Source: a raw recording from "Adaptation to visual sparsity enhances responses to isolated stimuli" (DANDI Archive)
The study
The authors image genetically targeted neurons of the motion-vision pathways in the optic lobe of living, head-fixed Drosophila by two-photon microscopy while the fly views light and dark patterns. They ask how these neurons adapt to stimulus sparsity, that is, whether contrast changes are rare and isolated or dense.

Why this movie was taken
It is one of many recordings covering several cell types (here L3; others include Mi1, Tm2 and T4/T5). L3 are lamina neurons postsynaptic to photoreceptors. They express GCaMP6f (brighter = more calcium; file genotype +;UASGC6f_+;0595_+). Female, 2-7 days old; one optical plane, 930 nm excitation. Top: fluorescence. Bottom: difference from each pixel's median in this clip (grey none, white brighter, black dimmer). The clip is the first minute of 15 min: 195 frames, 4 raw frames averaged into each, about 0.31 s apart at the stated 13 frames/s (the file also carries a conflicting rate of 3). Background subtracted and smoothed; alignment jumps undone in 3 raw frames. Stimulus identity and times, and spatial scale, are not recorded; orientation may be rotated or mirrored. Speckle is photon noise; paired black and white edges may be tissue motion; faint stripes may be stray stimulus light. Averaging hides fast changes. The clip was not chosen for its content and may be uneventful.

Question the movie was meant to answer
Does calcium in L3 neurons change during visual stimulation, and if so where and when?

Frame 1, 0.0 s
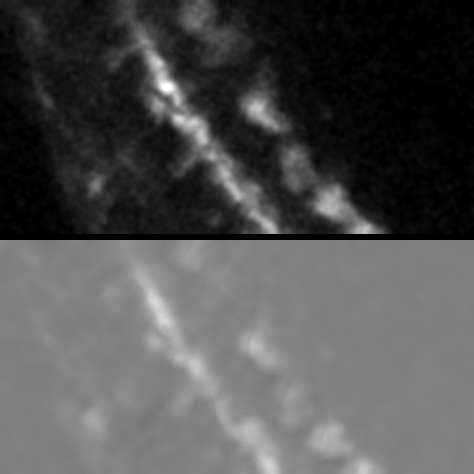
The labelled L3 neurons start the minute brighter than their own clip median. The beaded band, the row of separate swellings and fainter patches beyond the band are all pale in the difference panel. Elevated calcium across many columns would produce this, perhaps because the fly is in darkness or has just seen a dimming, but bleaching or a focus drift later in the clip could too. Few dark edges accompany the pale ones, so sideways motion alone is an unlikely explanation.

L3 is known to occur once per visual column, taking input from photoreceptors R1–R6 in the lamina and sending an axon to medulla layer M3 (PMC3398394). Photoreceptors release histamine in light, which opens chloride channels and hyperpolarizes L3. Dimming relieves this inhibition, L3 depolarizes, and calcium entering its terminals drives release. Other work shows that L3 responds in a sustained way, most strongly in the dimmest light, and carries luminance, helping downstream pathways correct contrast (PMC8967382).

The band is probably the row of L3 columnar terminals lying side by side in one layer. The swellings could be another part of these cells, or other cells in the driver line; one frame cannot decide. The experiment asks whether contrast changes move GCaMP6f signal here, together or column by column.

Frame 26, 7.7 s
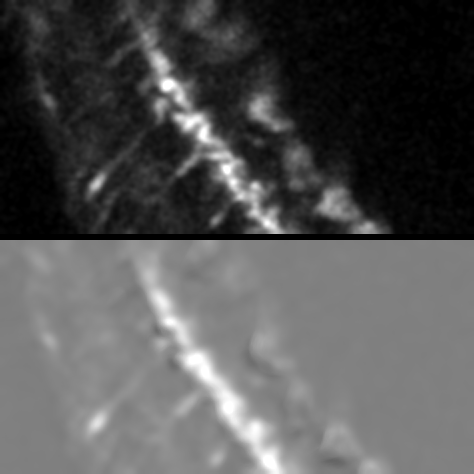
The L3 terminals begin to follow a two-second light-dark rhythm, and all columns take part. The band brightens in the first second, stays high until about 4 s, sinks over 4.3–4.9 s, jumps back by 5.5 s, sinks again to 7.1 s and jumps at 7.4 s. Photoreceptor histamine would hyperpolarize L3 during each bright phase and release it at each return to darkness, and the steep rises with slower decays suit such repeated depolarization. The visual explanation is strong because Mi1, an ON cell, peaks at 4.9 and 6.8 s in another fly filmed over the same first minute, when L3 is low here. Faint light in the unlabelled background also rises in the L3 troughs.

Better focus probably adds to the first rise, since thin side processes and a bright varicosity sharpen then, but it cannot explain a repeat that keeps its beads in place.

The band resolves into beads joined by thin processes from one side, as L3 axons entering M3 would look. The swellings follow the rhythm only weakly and drift back toward their median, so they are probably another compartment or cell type.

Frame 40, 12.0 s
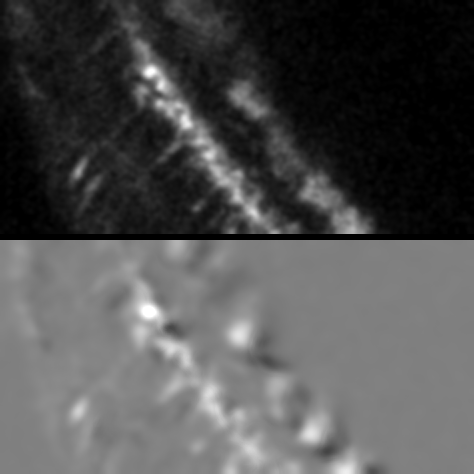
The L3 terminals complete two more cycles of the two-second rhythm before the labelled neuropil is displaced. The band decays to about 8.9 s, jumps at 9.2–9.5 s, decays to 11.1 s and jumps again at 11.4 s, in all columns together, with its beads in place and the swellings changing much less. L3 released from inhibition at each dark phase would do this. In another fly, ON-type Mi1 cells peak at 8.9 and 11.1 s, when L3 is at its lowest, so a shared light-dark stimulus explains the cycles better than spontaneous activity or focus. The bright varicosity rises and falls with the band, so it probably belongs to the same cells.

Between 11.7 and 12.0 s the band, the swellings and the varicosity shift together, mostly along the layer, leaving paired pale and dark edges. The fly's own muscle activity, such as a proboscis or body movement pulling on the brain, could do this, and so could a brief alignment error. The band's look after the shift cannot be read as a fall in calcium.

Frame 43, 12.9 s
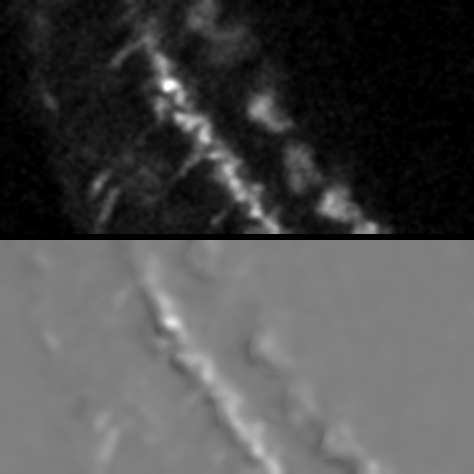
The labelled neuropil springs back almost at once, so this was a brief, reversible displacement, as a short muscle contraction tugging on the brain or a momentary alignment error would cause. The 12.3 s frame catches the tissue in two places, with the brightest bead and the side processes doubled, so the return takes less than the roughly 0.3 s averaged into it. By 12.6 s the beads have settled and the gaps between swellings reopen; both hold through 12.9 s.

Back in place, the L3 terminals are in the low part of their two-second cycle. The band falls a little further between 12.6 and 12.9 s, still slightly above its median, while the swellings sit near theirs with slim dark edges from a small leftover offset. The fall comes when ON-type Mi1 cells of another fly are rising, so renewed light probably hyperpolarizes L3 again. The jolt has not broken the rhythm.

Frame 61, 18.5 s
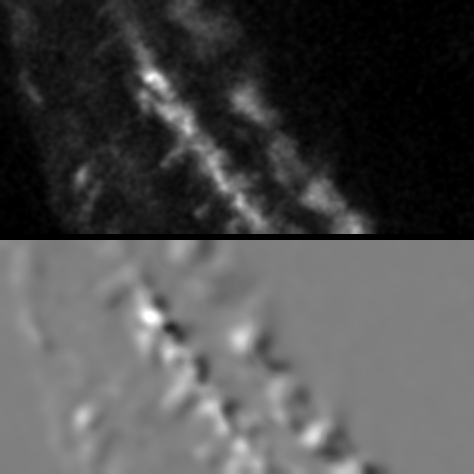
The L3 terminals keep following the two-second rhythm through three more cycles before a second jolt moves the tissue. The band jumps along its whole length near 13.5, 15.5 and 17.5 s and decays between, always above its median. Its beads hold place and shape, the middle side process and the varicosity brighten with it, and the swellings barely follow. L3 released from histamine inhibition at each dark phase explains this: Mi1 cells, which respond to brightening, peak in another fly at 12.9, 15.1 and 16.9 s, just before each L3 rise. Stray light would lift the band and background together, whereas here the faint background light is highest when the band is low.

The uppermost side process does the reverse, brighter when the band is low and fading when it rises, so it probably belongs to a cell excited by light. The troughs also become shallower in absolute brightness, through bleaching or a falling resting level.

By 18.5 s band, swellings and varicosity have shifted together, leaving paired pale and dark edges. A second displacement some six seconds after the first suggests recurring muscle activity or a recurring alignment error, so the band's dimmer look is not evidence of falling calcium.

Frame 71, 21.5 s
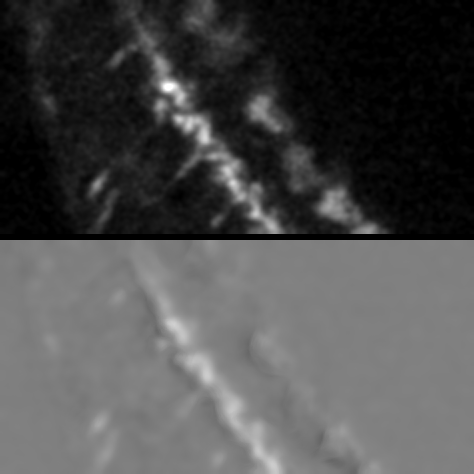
The L3 terminals lose their two-second rhythm: after 17.5 s their calcium decays without another regular sharp jump while the tissue shifts. The band sinks close to its median by 19.4 s and stays nearly flat to 21.2 s. ON-type Mi1 cells in another fly also stop cycling after 16.9 s and rest by about 19 s, so the flickering stimulus has probably ended and left steady light or darkness.

Between 21.2 and 21.5 s the band then brightens by about 15% along its length, most at its upper end, while its beads keep their places and the swellings barely change. Mi1 shows nothing at this time, and one side process looks longer and crisper, so recovering focus after the shifts or spontaneous activity explains it better than a dimming.

The tissue returns by 19.1 s, shifts the same way at 20.0 s as at 18.5 s, and is back by 20.6 s. The beads and side processes stay sharp while displaced, so this shift looks mainly sideways; muscle activity or an alignment error could cause it.

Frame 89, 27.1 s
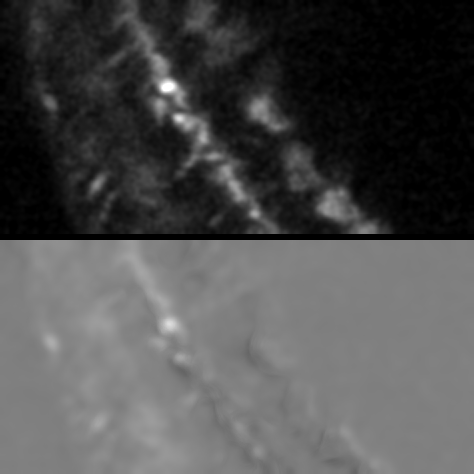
The L3 terminals first lose calcium, then a new rise begins in the upper columns only. The band falls from 21.5 s, reaches its median by about 23 s and stays just below it. From 25.8 to 26.8 s it dips further in every column, to about three quarters of its median, with the tissue almost still. L3 hyperpolarized by brightening would do this, and ON-type Mi1 cells of another fly rise from 25.5 s.

At 27.1 s the upper end of the band and its brightest bead jump well above their median, the middle reaches it and the lower end stays below. Diffuse signal beside the band and the isolated varicosity at the far edge brighten too, the varicosity already at 26.8 s. The registered position shifts only slightly, so this graded pattern is better explained by calcium entering some columns first, as darkness reaching one part of the visual field before another would cause, than by movement. Slight defocus of the upper side process may blur it.

A faint line crosses toward the swellings; it could be stray light or a thin labelled neurite.

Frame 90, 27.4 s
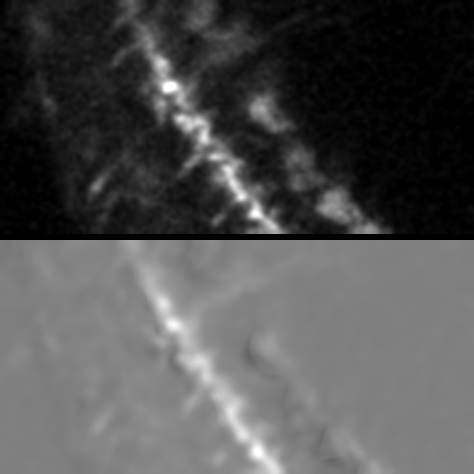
The lower L3 terminals join the calcium rise, completing a sequence along the band from upper to lower columns. In about 0.3 s the whole band comes to stand well above its median, with the largest gain in the lower columns that stayed flat at 27.1 s. The lower end reaches half its rise roughly 0.2 s after the upper end, close to the limit set by the frame averaging. GCaMP6f can rise this fast. The isolated varicosity and part of the diffuse signal fade as the lower band brightens, as if neighbouring layers follow the same columns slightly ahead.

The beads hold their places and the swellings change little, so refocusing is at most a minor part. Darkness returning across the fly's view would depolarize the columns in turn. A visual cause is likely because the rise follows the dip seen while Mi1 cells in another fly were brightening, and those cells pass their peak now.

The faint line toward the swellings persists and continues past the diffuse patch, so it may be a labelled neurite rather than stray light.

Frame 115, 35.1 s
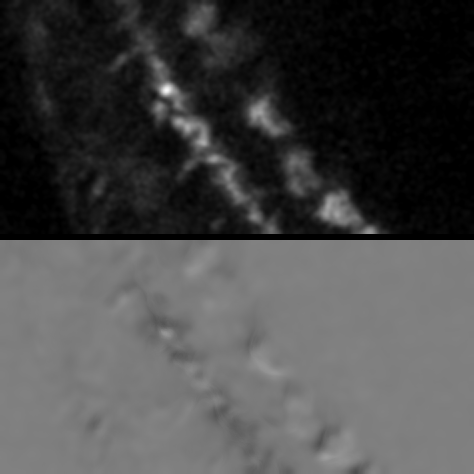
The L3 terminals lose their shared calcium rise and then enter a quiet stretch. Between 27.4 and 28.3 s the band falls from about 1.5 times its median to that level in all columns, while its beads keep their places and the swellings change little. GCaMP6f can decay this quickly, so the 27.4 s elevation was a brief calcium transient.

The band then stays near its median and drifts below it by 33.8 to 35.1 s, most at the lower end, without the large shared swings seen earlier. Unchanging illumination would leave L3 calcium steady, and ON-type Mi1 cells in another fly are also silent from about 30 s, so a pause in the stimulus explains the quiet better than a chance lull. Slow bleaching or a small drift in position may add to the decline. The brightest bead's pale spot is flanked by dark edges like those at the swellings, so a small tissue shift explains it better than local calcium entry.

The thin line toward the swellings also disappears by 28.6 s. A neurite leaving focus or losing calcium would do this, as would stray light ending, so its identity stays open.

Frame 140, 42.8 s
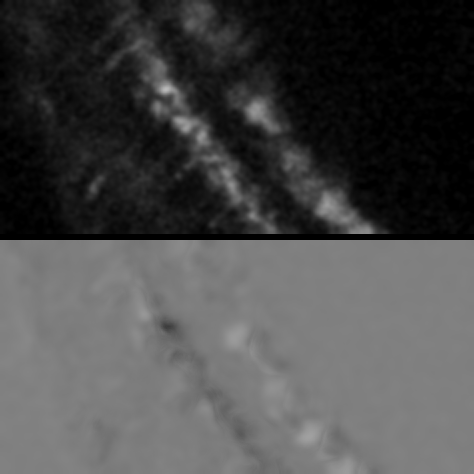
The L3 terminals break their quiet stretch with a calcium rise that runs from lower to upper columns. The band stays below its median until 39.4 s. At 39.7 s its lower end jumps well above median while the upper end has barely moved, and at 40.0 s the whole band is raised, most at the top. It decays over one to two seconds and is below its median again by about 41.5 s.

The tissue is briefly displaced at 39.4–39.7 s, which blurs the first step. Even so, L3 terminals of another fly, filmed at the same recording time, also brighten from lower to upper columns at 40.2–40.5 s, and ON-type Mi1 cells in a third fly are active from 37.8 to about 40.5 s. A bright pattern crossing the view and giving way to darkness, column by column, would produce this, so a visual cause is very likely.

The thin line toward the swellings returns with this rise and the isolated varicosities brighten too, as around 27 s, which suits labelled neurites sharing the band's activity.

By 42.8 s patches appear where the gaps between swellings were, as averaging two tissue positions would produce, so the band's dimmer look there is not good evidence of falling calcium.

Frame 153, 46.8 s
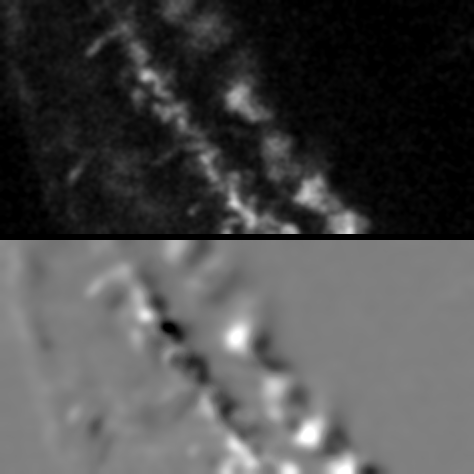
A few neighbouring columns at the lower end of the band raise their calcium first, as the start of another sequence. Between 46.5 and 46.8 s the lower L3 terminals and their short side branches brighten sharply, and bright spots appear beside them at the field edge. The upper and middle beads dip instead, and the adjacent swellings keep their place and shape, so sideways motion cannot explain the contrast. Brightening still reaching the upper columns while darkness reaches the lower ones would hyperpolarize and depolarize L3 in this pattern. Visual drive is likely: at 46.7 s the L3 terminals of another fly also rise at the lower end alone, and Mi1 cells in a third fly peak at 46.2–46.5 s.

Before that, the tissue flips between two positions and then stays displaced from 45.5 s. It returns each time to nearly the same offset, as sustained muscle tension or a fixed alignment error could give, so the paired edges in this stretch report position, not calcium.

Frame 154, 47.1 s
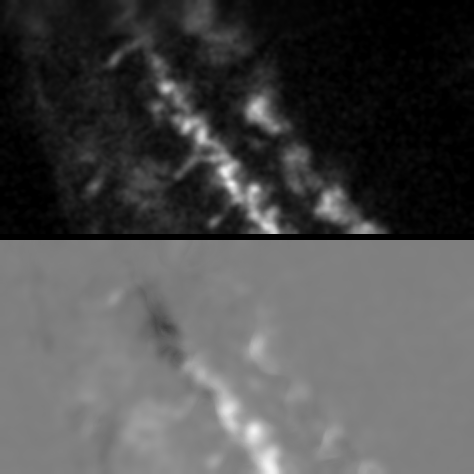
The lower L3 terminals keep their raised calcium as the tissue returns, and columns further up the band now join them. The band and swellings return together to their usual place without doubling. The swellings match their median apart from slim pale edges, so sideways movement no longer explains the difference along the band: its lower beads stand well above their median, its middle beads reach it, and its uppermost stretch sits below.

This graded pattern fits a calcium rise passing through neighbouring columns, as a dark edge or patch moving over the visual field would cause. The L3 terminals of another fly show the same gradient at the same recording time, so stimulus-driven progression is likelier than a chance spontaneous event. The diffuse signal beside the lower columns rises steeply as well, and the middle side process brightens and sharpens, so better focus may add a little.

The bright spots at the field edge have been carried out of view, so their loss does not mean calcium fell.

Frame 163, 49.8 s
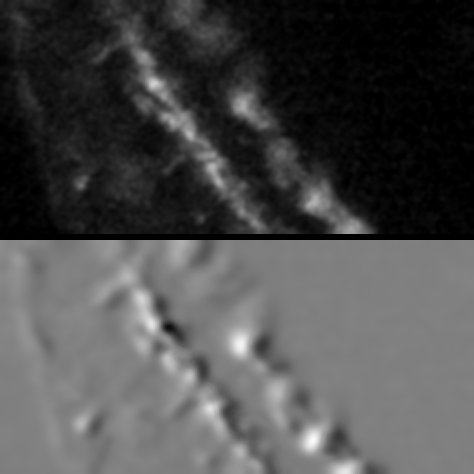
The L3 terminals carry their calcium rise along the band as a wave, from its lower columns to its upper ones. At 47.4 s the upper columns, below their median 0.3 s earlier, stand well above it, while the lowest beads are already dimming. By 48.0 s only the upper end stays clearly raised. Half-rise passes from the lower to the upper end in about 0.4 s. The beads and swellings hold their places, so tissue movement explains this poorly. The diffuse signal beside the band moves up the same way, as if a neighbouring layer follows the same columns.

Because medulla columns map visual space, a dark edge or bar crossing the fly's view would produce this sequence. Another fly's L3 terminals run the same way between 46.7 and 47.6 s of their recording, so the stimulus, not a spontaneous wave, very probably drives it.

A smaller rise follows in all columns together at 48.6–49.2 s, without a matching change in the swellings. It then fades as the tissue shifts again by 49.8 s, when motion within the averaged frames probably blurs the beads.

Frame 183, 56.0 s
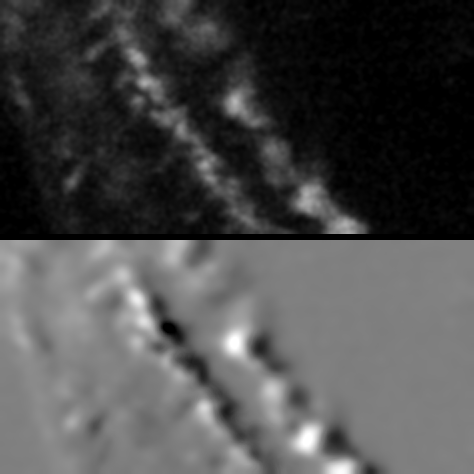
The L3 terminals stay quiet through most of this interval, with no shared rise or travelling wave until its last frame, while the tissue settles into a displaced position. The band dims modestly relative to the swellings, mostly early on, then holds nearly steady through 55.1 s. L3 calcium is therefore probably low under an unchanging view, and ON-type Mi1 cells of another fly are silent until about 54.5 s. Everything stays offset by the same sideways amount for over five seconds, so sustained muscle tension or a fixed alignment error fits better than a single twitch; the paired edges report this offset, not calcium.

At 56.0 s the columns diverge. The uppermost terminals rise by about half and diffuse signal doubles beside the upper side processes, while the middle and lower columns dip. Brightening would hyperpolarize those lower columns while darkness already reaches the upper ones, and Mi1 cells in the other fly peak at 55.7 s. A shared depth shift would not raise one end of the row as the rest falls, so a new sequence along the band has probably begun.

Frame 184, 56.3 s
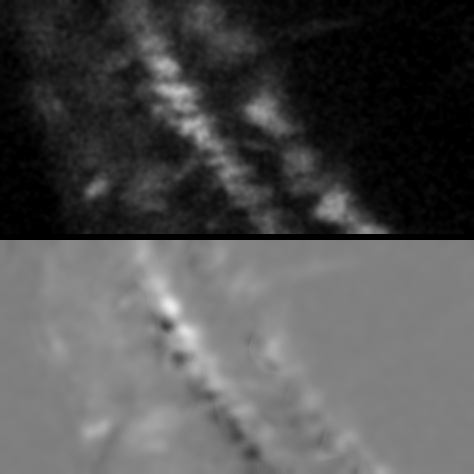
The upper and middle L3 terminals raise their calcium as the tissue springs back from its five-second displacement. Band and swellings return together in about 0.3 s. The swellings now lie close to their median, but the upper band stands well above its own, with a weaker gain in the middle and none yet at the lower end. A simple sideways return would not favour the band, or part of it, in this way.

Diffuse signal, beside the upper side processes at 56.0 s, now extends to the lower ones as well, next to a brighter varicosity, and the thin line beyond the swellings reappears. This resembles 27.1 s and continues a sequence from upper to lower columns, as a moving dark edge would cause. The L3 terminals of another fly rise from the upper end about half a second later in their own recording, so a stimulus is the likelier driver. The beads look broad and ragged, probably because positions are averaged, so the exact size of the rise is uncertain, and the lower columns have yet to follow.

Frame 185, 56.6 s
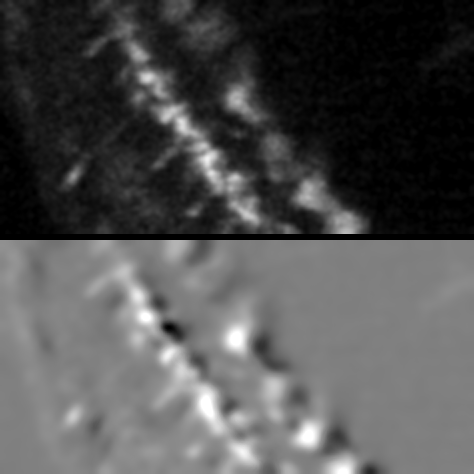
The lower L3 terminals have now joined the calcium rise, completing a sequence along the band from upper to lower columns. The lower beads, dim at 56.3 s, roughly double and now exceed the upper ones, which are already dimming, while the swellings change little in brightness. Half-rise takes about 0.45 s to pass along the visible row. All labelled structures have jumped sideways again, so the paired edges report displacement, but sideways movement cannot change the balance between columns. The beads and side processes are crisp and the diffuse signal beside the lower processes has faded, so less motion blur may exaggerate the gain.

The order repeats that at 27.1–27.4 s, as darkness sweeping across the fly's view would produce. The faint line beyond the swellings dims but shifts with the tissue, as a labelled neurite would, and a second short streak brightens at the field edge. The streak could be another neurite active a little later or stray stimulus light.

The return at 56.3 s lasted only about 0.3 s, so it did not end the displacement, and an alignment error remains possible.

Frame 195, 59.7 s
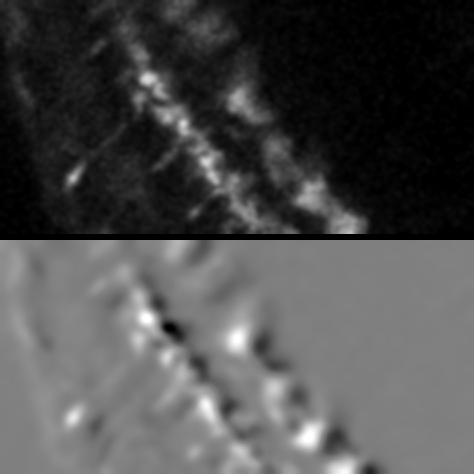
The L3 terminals lose the calcium gained during the sequence along the band, then rise together again and decline only partly. The band dims in all columns within about 0.6 s, reaches its lowest level near 57.5 s, brightens along its length by 58.2 s with no lag between its ends, and stays above that low through 59.7 s. Because the beads keep their displaced positions and the swellings change much less, this fall and return report calcium; the unchanged paired edges report only the offset.

The isolated varicosity dims and recovers with the band, roughly tripling from 57.5 to 58.2 s, and a thin process now links it toward the middle beads, so it probably lies on an L3 axon. The upper side process fades meanwhile, as it did in the dark phases of the early flicker, so a cell excited by light could explain it, besides a small depth change.

Light and then darkness over the whole view would hyperpolarize and then release all columns at once. ON-type Mi1 cells of another fly make a second peak at 57.5 s, exactly at the L3 low, so a visual cause is very likely.

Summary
L3 neurons repeat once per visual column. Known work shows that light inhibits them through photoreceptor histamine, and that dimming depolarizes them and raises calcium in their M3 terminals (PMC8967382). The beaded band with thin side processes is probably a row of these terminals, while the separate swellings are of unknown identity.

From about 4 to 18 s the terminals follow a two-second rhythm in all columns together, rising sharply near 5.5, 7.4, 9.5, 11.4, 13.5, 15.5 and 17.5 s and decaying between. The rhythm then stops. Isolated events follow, separated by quiet stretches: a rise from upper to lower columns at 27.1–27.4 s, from lower to upper at 39.7–40.0 s and again at 46.8–47.7 s, from upper to lower at 56.0–56.6 s, and in all columns together at 58.2 s. Most are preceded by a dip. The swellings scarcely follow. The band also declines slowly through the minute, through bleaching or a falling resting level.

The tissue shifts repeatedly and nearly rigidly, briefly at 12.0, 18.5, 20.0 and 39.4 s and often or for longer from 43.1 s, through muscle activity or alignment errors.

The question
Yes. Calcium in the probable L3 terminals changes during visual stimulation, although this file lists no stimulus times. Mi1 ON cells of another fly, filmed over the same first minute, show the same two-second rhythm, peaking at 4.9–16.9 s when L3 is lowest, and respond again around 27.7, 39.5, 46.3, 55.7 and 57.5 s. A second L3 fly repeats the lower-to-upper sequences near 40.3 and 47 s and an upper-to-lower one near 57 s. Faint background light rises in the L3 troughs. Different animals would not share this timing by spontaneous activity, movement or focus changes. The response is where the beads are: all columns together in the flicker, one after another in the later events. L3 rises as light probably gives way to darkness, the polarity expected of it.

The exact patterns remain inferred. The 21.5 s rise has no Mi1 counterpart and may be focus or spontaneous activity. Frames at 18.5, 49.8 and 59.7 s show paired edges from displacement that are not calcium changes.

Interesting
1. Calcium runs along the columns in both directions, crossing the visible row in roughly 0.2–0.5 s. Edges or bars sweeping across the fly's view in opposite directions would do this. I am confident in the order at 40 and 47 s, which a second fly repeats, and fairly confident in the others. Logged stimulus frames and faster sampling would give the speed and field position of each column.

2. The swellings barely share the band's changes: about 6–11% in the flicker, much of it background, against about 36% in the middle of the band. They may be cell bodies, another cell type in the driver line or an L3 compartment with different calcium handling. I am fairly confident of the difference but not of its cause. Sparse multicolour labelling and layer markers would identify them.

3. One side process at the band's upper end brightens when the band dims in the flicker, while the isolated varicosity follows the band strongly, by about 60%. The first may belong to a light-excited cell in the driver line, and the second to an L3 axon that carries calcium outside the terminal layer. Confidence is moderate for the varicosity and lower for the side process, which small depth shifts also affect. Volumetric imaging of single cells and a presynaptic marker would test both.

